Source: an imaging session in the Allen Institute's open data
# Fast motion quiets most inhibitory cells of visual cortex, and slower motion can make them ring

A strong visual stimulus is expected to recruit inhibition. In the upper layers of this mouse's primary visual cortex, it mostly did the reverse. Fast-drifting stripes lowered the activity of 87% of the inhibitory neurons and raised it in only 8%, most of them in the deeper half of the imaged tissue. The typical inhibitory cell was busier in front of a blank grey screen.

Slower stripes did something else. When the mouse sat still, they often threw the inhibitory network into a rhythm of about five beats per second, which quickened as contrast rose. When the mouse ran, the rhythm stayed away while the stripes were on, yet a few beats could break through just after they vanished.

## The cells and the experiment

Cortical inhibitory neurons fall into a few families. Parvalbumin (PV) cells inhibit the cell bodies of excitatory neurons and tend to follow local excitation. Somatostatin (SST) cells inhibit dendrites and other inhibitory cells, and respond well to large, high-contrast patterns. VIP cells inhibit SST cells, are inhibited by them in turn, and become active with arousal. Other types, including neurogliaform cells, populate layer 1.

This 15-week-old male mouse expressed the fast calcium indicator jGCaMP8s across inhibitory families, so all could be watched together, though none could be identified. Eight planes, each 400 µm wide and from 46 to 324 µm deep, were imaged about 9.5 times a second for 63 minutes. They span roughly layer 1 to the bottom of layer 2/3. They held 588 cells, counting once those that seemed to appear in two planes.

The mouse had no task and was free to run on a disc. It saw 1,092 drifting gratings in eight directions, each for two seconds with one second of grey between. Two blocks varied contrast from 5 to 80% at a drift rate of one cycle per second (1 Hz). Two others varied drift rate from 1 to 15 Hz at 80% contrast. Six minutes of grey divided the session. The mouse ran for 74% of the first 24 minutes and 4% of the remainder.

The logged stimulus times ran 20 seconds ahead of the responses in all four blocks and were shifted to match. The contrast, rate and direction of each grating were inferred from its code number, the listed settings and the responses. Below, a response is the change in fluorescence from just before a grating to its final second, as a percentage of the cell's resting brightness. Cells are said to rise or fall when that change is statistically reliable across trials.

## 1. Fast gratings suppress nearly the whole population

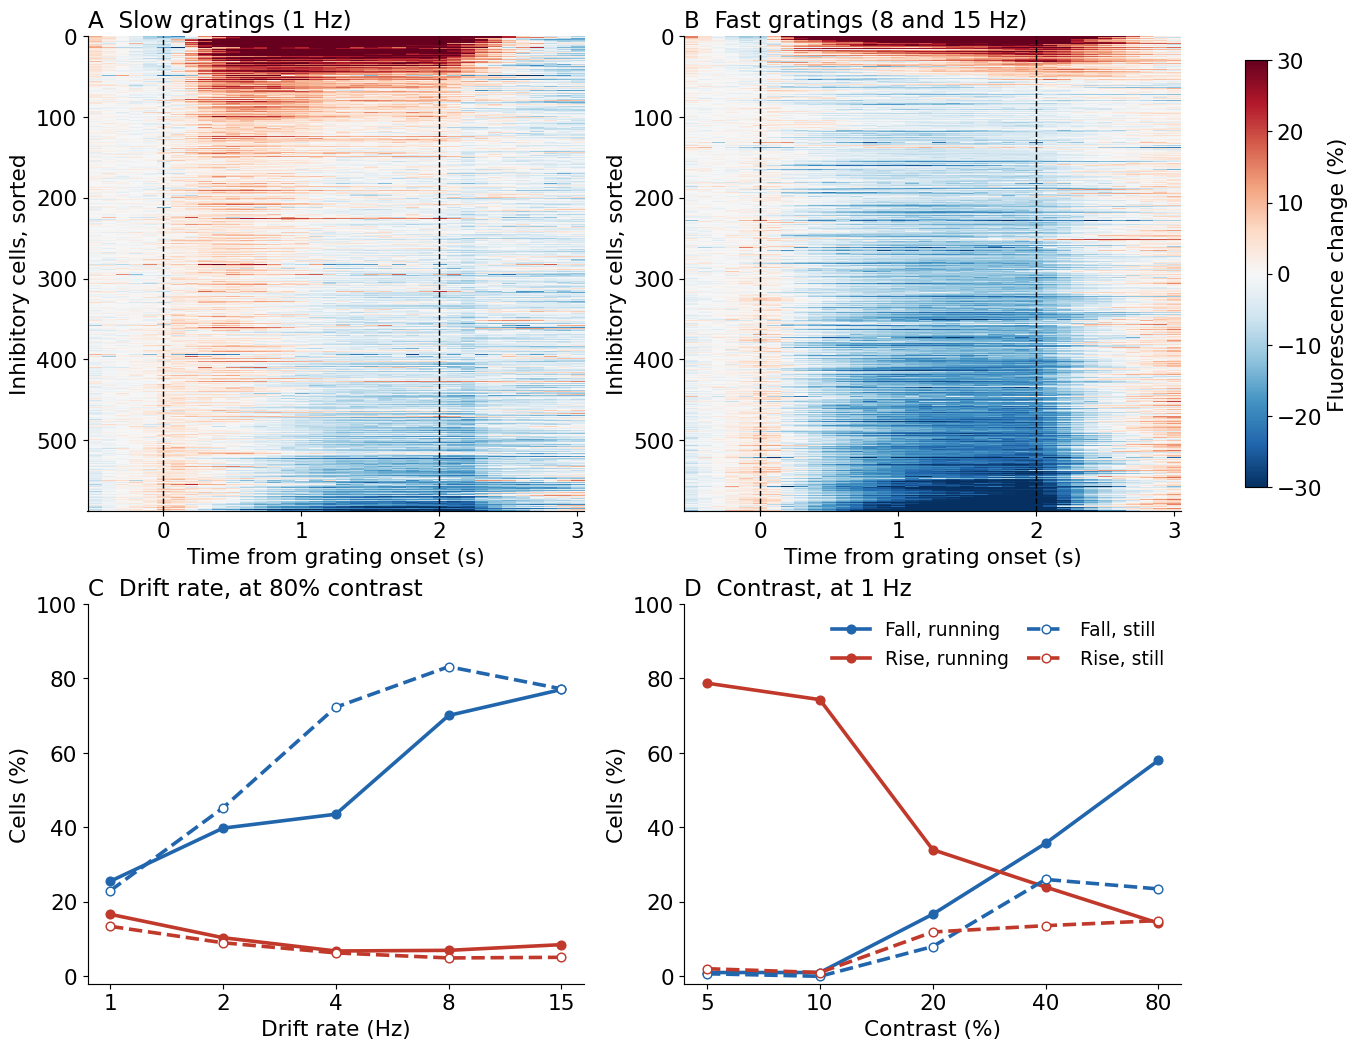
*A and B: every cell's mean response to 80% contrast gratings, ordered using separate trials. Dashed lines mark onset and end. C and D: the share of cells that rose or fell.*

Suppression spread as the stripes moved faster. The share of cells that fell was 35% at 1 Hz, 48% at 2 Hz, 76% at 4 Hz, 86% at 8 Hz and 83% at 15 Hz. In the contrast blocks, the same 1 Hz grating lowered more cells, 56%. With the two fastest rates taken together, 511 of 588 cells fell, by a median of 12%, and 47 rose. In the layer 1 plane, 67 of 69 cells fell. At 1 Hz the population rose briefly before sagging. At the fast rates, two thirds of the cells were already below baseline within half a second.

The effect of fast gratings was stable: 84% of cells fell in each of two blocks that began 34 minutes apart. It did not need a change in behaviour, since 81% fell during running and 87% during stillness. Nor was it merely the fading of a rebound from the previous grating, because 85% of cells sank below their level during the long grey period.

The surrounding mesh of labelled axons and dendrites, the neuropil, dimmed too, and its light leaks into each cell's signal. Yet 76% of cells still fell with the neuropil signal subtracted in full. Dimming by blood flow is an unlikely cause, because recovery began within about 0.2 seconds of the grating's end.

Some suppression was expected, since large, high-contrast gratings suppress many VIP cells (Millman and colleagues, 2020). But with brief 2 Hz grating patches, Bugeon and colleagues (2022) found most inhibitory families predominantly excited, and only the small Sncg family uniformly suppressed. Here the suppressed cells are far too numerous to belong to one family.

A plausible mechanism is a loss of excitation. Inhibitory cells draw much of their input from local excitatory neurons, and cortex operates in a regime where the two populations tend to rise and fall together (Sanzeni and colleagues, 2020). If fast gratings drive few excitatory cells while recruiting a small source of inhibition, the whole network could settle at a lower level. Excitatory cells were not recorded, so this remains an inference.

## 2. A minority is driven, and drift rate decides which cells

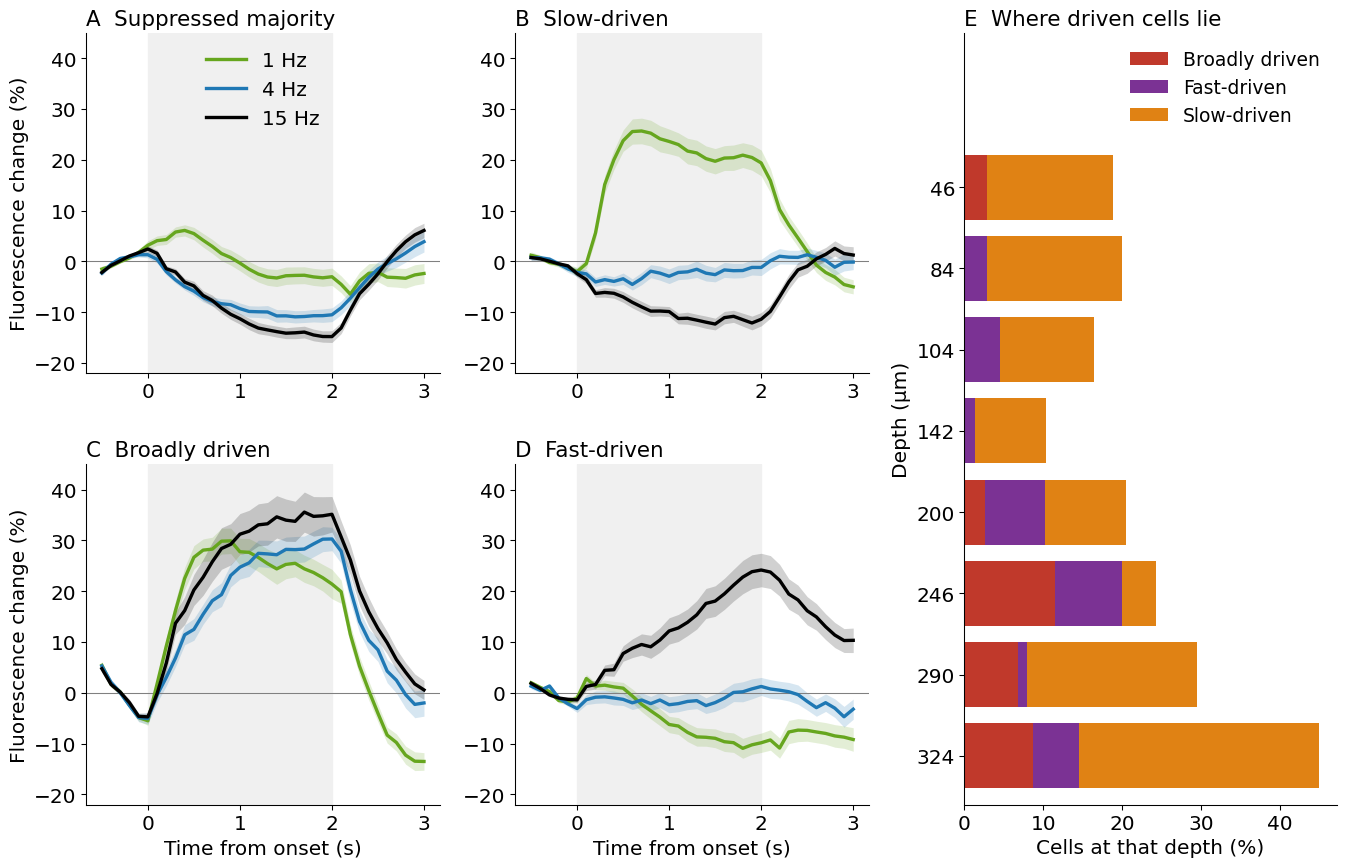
*A to D: mean responses of four groups, on trials not used to choose the cells. Grey marks the grating and bands show standard errors. E: the driven groups by depth.*

The suppressed majority, 432 cells, fell to fast gratings and showed no lasting rise to slow ones. Another 136 cells were driven by high-contrast gratings, in three ways. These groups are convenient divisions of what may be a continuum.

Eighty-nine cells were slow-driven, and 79 of them reversed sign when the stripes sped up. They rose by 16% at 1 Hz (21% for the more reliable ones in panel B), barely changed at 4 Hz and fell by 11% at 15 Hz. They occurred at every depth.

Twenty-four cells were broadly driven, rising by 25 to 37% at every drift rate. They needed contrast: their response was 1% at the lowest contrast and 34% at the highest. Twenty-two of them lay at 200 µm or deeper.

Twenty-three cells were fast-driven, the mirror image of the first group. They fell by 9% at 1 Hz and rose by 18% at 15 Hz. They were also sluggish, taking a full second to reach half their final response, against 0.4 seconds for the broadly driven cells. Altogether, fast gratings excited 13% of cells at 200 µm or deeper and 3% of those above.

The broadly driven cells resemble SST cells in their need for high contrast (Millman and colleagues, 2020). SST cells inhibit most other inhibitory types, so a tempting guess is that these few deep cells quiet the rest. Yet across repeats of the same fast grating, a stronger response in these cells did not bring deeper suppression of the majority (correlation −0.05 when still and +0.18 when running, neither reliable). Shared excitation could hide such a link, or the source could lie below the imaged planes. The slow ramp of the fast-driven cells might reflect synapses that strengthen with use, or gradual release from inhibition.

## 3. Movement lifts the level from which cells fall

Running raised mean activity in 82% of cells in both drift-rate blocks, and lowered it in both in 9%. In the block where running and rest alternated, the mean rise was 21%. Running also enlarged visual responses of both signs. The majority fell by 19% to fast gratings during running, from a higher starting level, and by 9% during stillness. Slow-driven cells rose to their preferred gratings by 24% and 8% respectively.

Locomotion itself was not required. Twenty-nine isolated fidgets, each moving the disc less than 3 cm in net, lifted 82% of cells, by a population mean of 16%. The rise came with the movement and outlasted it by about three seconds. This suggests arousal, perhaps carried by acetylcholine or noradrenaline, although no pupil record was available to confirm it. Pakan and colleagues (2016) likewise found PV, SST and VIP cells all more active during running with visual stimulation.

Faint gratings seemed more effective than strong ones. In the running mouse, 79% of cells rose during 5% contrast gratings, whereas 58% fell at 80% contrast. In the still mouse, mostly later in the session, only 2% rose to the faintest gratings.

Much of that apparent preference is probably recovery from the preceding grating. The rise at 5% contrast averaged 17% after a strong grating and 10% after a faint one. On three occasions when a blank followed a grating of 20 or 80% contrast in the same block, the population rose by 15 to 23%.

Part was visual, though, for 29% of cells fell when a 5% grating ended. And at 10 to 20% contrast, the direction inferred to be front-to-back raised the population by 18%, against 6% for the other directions. Millman and colleagues described this preference in VIP cells, for the kind of motion a mouse sees when it moves forward.

## 4. In the still mouse, gratings set off a 5 Hz rhythm

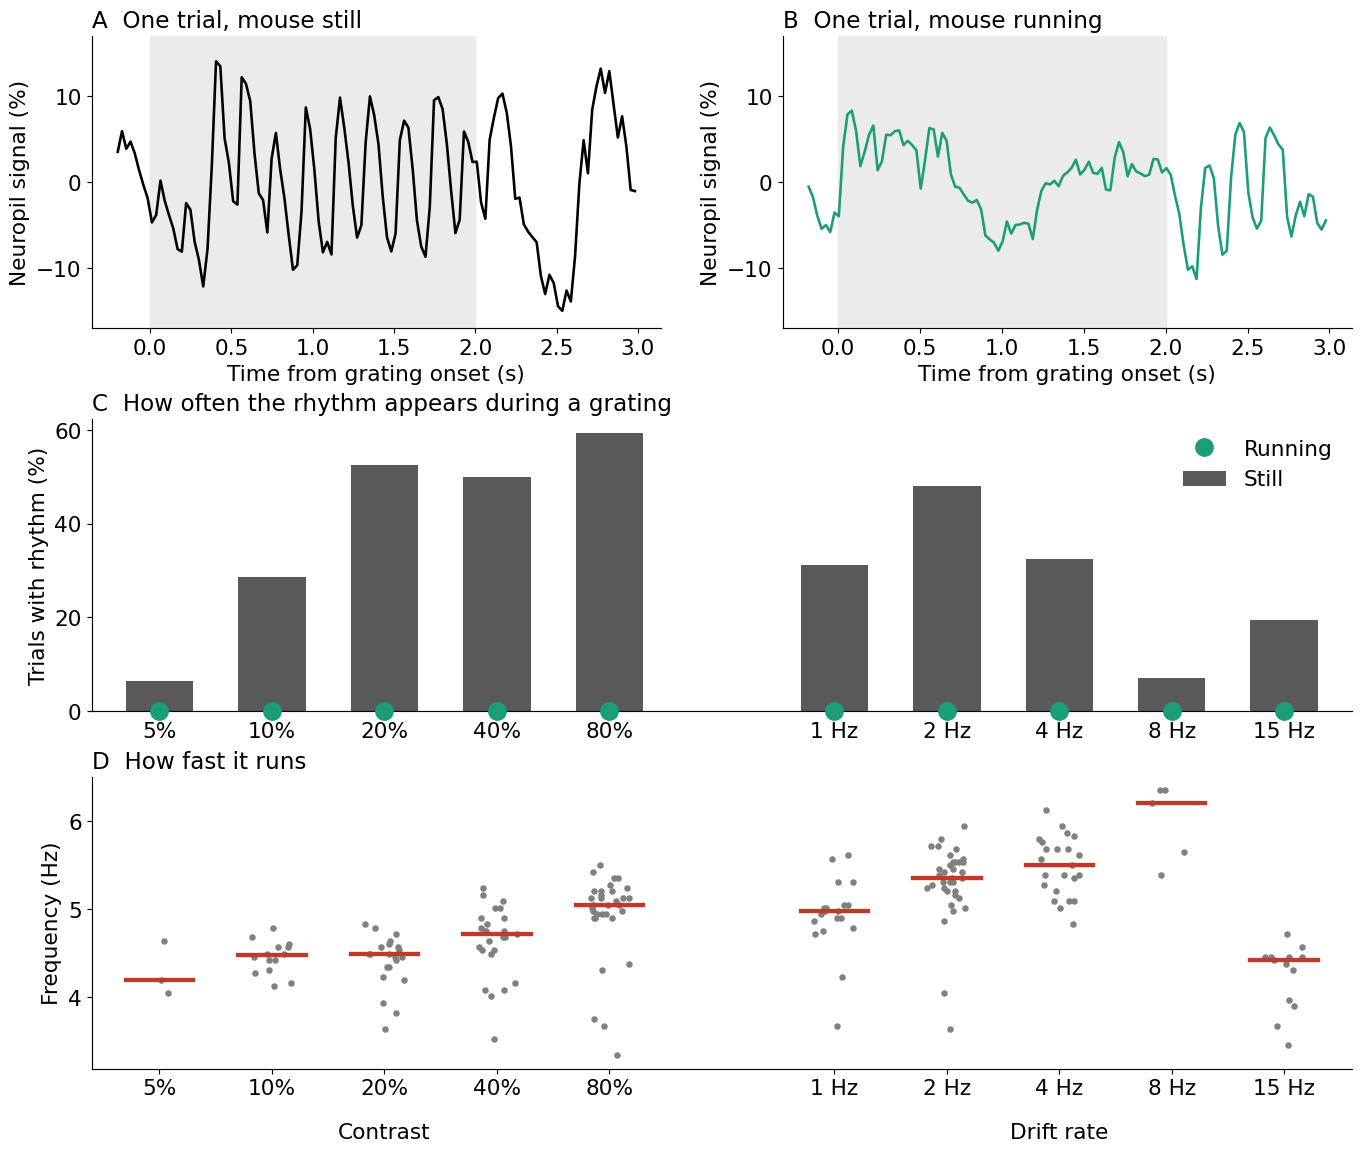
*A and B: clear single-trial examples with 80% contrast, 1 Hz gratings (grey), showing inhibitory neuropil pooled across planes with slow trends removed. C: how often the rhythm occurred. D: its frequency on each rhythmic trial, with medians in red.*

The planes were scanned in four staggered pairs, so activity shared across depths was sampled 38 times a second. At that resolution, the inhibitory neuropil often showed a train of regular beats during a grating, typically about 10% of its brightness from peak to trough. The median frequency was 5.0 Hz, and most episodes lay between 4.2 and 5.6 Hz.

A trial counts as rhythmic here if its power near 5 Hz exceeded that in 99% of quiet grey-screen periods. For gratings of at least 20% contrast drifting at 4 Hz or less, 155 of 349 still trials were rhythmic, and none of 229 running trials. Time in the session does not explain this. Within the block where the states alternated, the counts were 39 of 79 and none of 68.

The stimulus set the tempo without dictating the beats. Frequency climbed from 4.5 Hz at 10% contrast to just over 5 Hz at 80%. It climbed further with drift rate, to 5.35 Hz for 2 Hz gratings and 5.5 Hz for 4 Hz gratings. These are not multiples of the drift rates, and the beats lost their alignment to grating onset within about a second. The visual pathway therefore seems to contain an oscillator of its own, whose pace the stimulus adjusts.

At 8 Hz, where suppression in the still mouse was deepest, the rhythm ran near 6 Hz but appeared on only 7% of trials. At 15 Hz it returned on 19%, at a slower 4.4 Hz. Even the same grating (1 Hz, 80% contrast) evoked it on 59% of still trials in the contrast blocks but 31% in the drift-rate blocks. Unexpectedly, the gratings inferred to be oblique evoked it more often than horizontal or vertical ones, on 57% against 32% of trials, and the difference held in both kinds of block.

Cell bodies seemed to take part. About half stayed locked to the rhythm with the neuropil subtracted in full, nearly all within a quarter cycle of it. With ordinary subtraction, the swing was about 6% in the three deepest planes and 2 to 3% above. Breathing or brain movement should brighten some cells while dimming others, and should not depend on grating orientation. However, the raw swing in cell bodies was only about a fifth larger than in the neuropil around them. The network rhythm is thus more certain than any one cell's part in it.

The rhythm resembles the visually evoked 3 to 5 Hz oscillation that Einstein and colleagues (2017) found in the membrane voltage of mouse visual cortex neurons, although theirs was about equally likely at high and low arousal. Nestvogel and McCormick (2022) tied such activity to the loop between thalamus and cortex. One guess is that thalamic cells in a resting animal alternate between inhibition and rebound bursts, which running would discourage. The larger swing at depth, nearer the main thalamic input layer, fits that account without proving it. Alternatively, Gao and colleagues (2021) linked a 5 Hz rhythm to familiar stimuli and strengthened connections within cortex.

## 5. Slow and fast gratings end differently

When a fast grating ended, the suppressed cells sprang back. Within a second, 78% of all cells had risen in the running mouse and 84% in the still mouse, and the majority had regained its earlier level. After a strong 1 Hz grating, only about a fifth of cells rose.

Instead, the end of a slow grating brought a sharp further dip, deepest after about 0.2 seconds. In the running mouse this was often followed by a few beats at 5.3 Hz, as in panel B above. Across 78 running trials at 80% contrast, the rhythm's amplitude was three times greater after the grating than during it, and it increased on 83% of them. Faint or fast gratings left no such ringing.

Running therefore seems not to disable the oscillator. One interpretation is that slow gratings sustain both excitation and inhibition, and that abruptly removing the excitation leaves enough inhibition to start a few rebound cycles. Fast gratings would leave the network already quiet, with little to withdraw.

## 6. A grey screen releases the majority

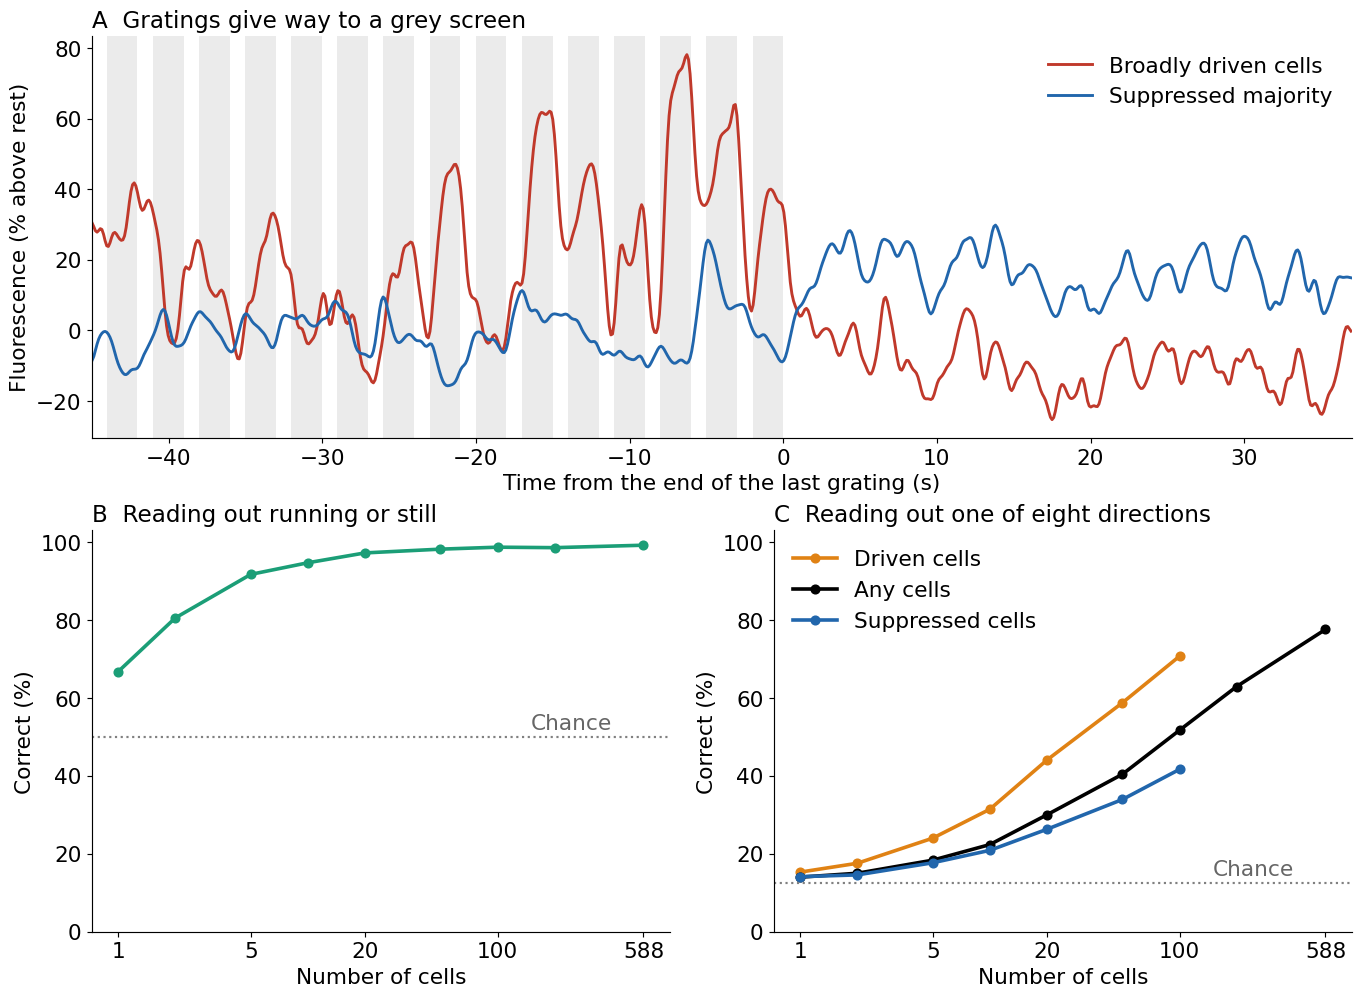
*A: two groups of cells as gratings (grey bars) give way to a blank screen. B and C: accuracy of reading behaviour or direction from randomly drawn cells, on held-out trials.*

When the first drift-rate block gave way to six minutes of grey, the populations traded places within a few seconds. Over the next half minute, with the mouse still, 83% of cells were more active than in the preceding minutes of gratings. The suppressed majority gained 19% and the broadly driven cells lost 24%. The majority's gain had more than halved by the end of the grey period, but 73% of cells remained above their earlier level. This transition happened only once. It suggests that a stream of strong gratings holds the network down continuously, with one-second gaps too short for full recovery.

On the grey screen the cells rose and fell together in irregular waves a few seconds long. One shared pattern carried 21% of the variance, against 1.4% with the cells' timing scrambled, and 97% of cells took part with the same sign. Even the broadly driven and suppressed cells, which gratings push in opposite directions, were weakly positively correlated (0.13 on average, or 0.04 with the neuropil subtracted in full). Their opposition is thus something the stimulus brings out.

Spontaneous activity did retain part of the visual organisation. Across cell pairs, correlation on the grey screen tracked similarity of grating responses (0.34, or 0.28 with the population-wide signal removed). It tracked shared trial-to-trial variability during gratings more closely (0.69). The same common inputs probably move these cells with or without a stimulus.

## 7. Five cells report running, but direction takes hundreds

A linear readout of five randomly chosen cells told running from stillness with 92% accuracy, and twenty cells reached 97%. Identifying one of eight directions of a strong, slow grating was much harder. Against a chance level of 12.5%, twenty cells gave 30%, a hundred gave 52% and all 588 gave 78%. The neuropil alone gave 46%. The full population identified drift rate on 64% of trials and contrast on 58%, where chance was 20%.

Direction information was concentrated in the driven minority, whose 136 cells reached 76%. The 432 suppressed cells still reached 58%. Of the full population's 97 errors, 79 named the exactly opposite direction. These cells signal the orientation of stripes far better than which way they move, as expected if they pool excitatory neighbours with opposite preferences.

State mattered here too. With matched stimuli and equal numbers of trials, direction was read correctly 79% of the time during running and 60% during stillness. The 5 Hz rhythm had no clear cost. Among all still trials, accuracy was 71% with it and 78% without, a gap that was not reliable among repeats of the same grating.

## What this session suggests

In this patch of cortex, movement lifted most inhibitory cells together, strong and fast patterns pushed most of them down, and a small minority carried the best description of the stimulus. That is one hour in one mouse, seen through calcium signals that do not measure the inhibition delivered to target cells. The most useful next facts would be the molecular identity of the 47 cells that fast gratings excite, and whether the neighbouring excitatory cells fall quiet along with the rest.

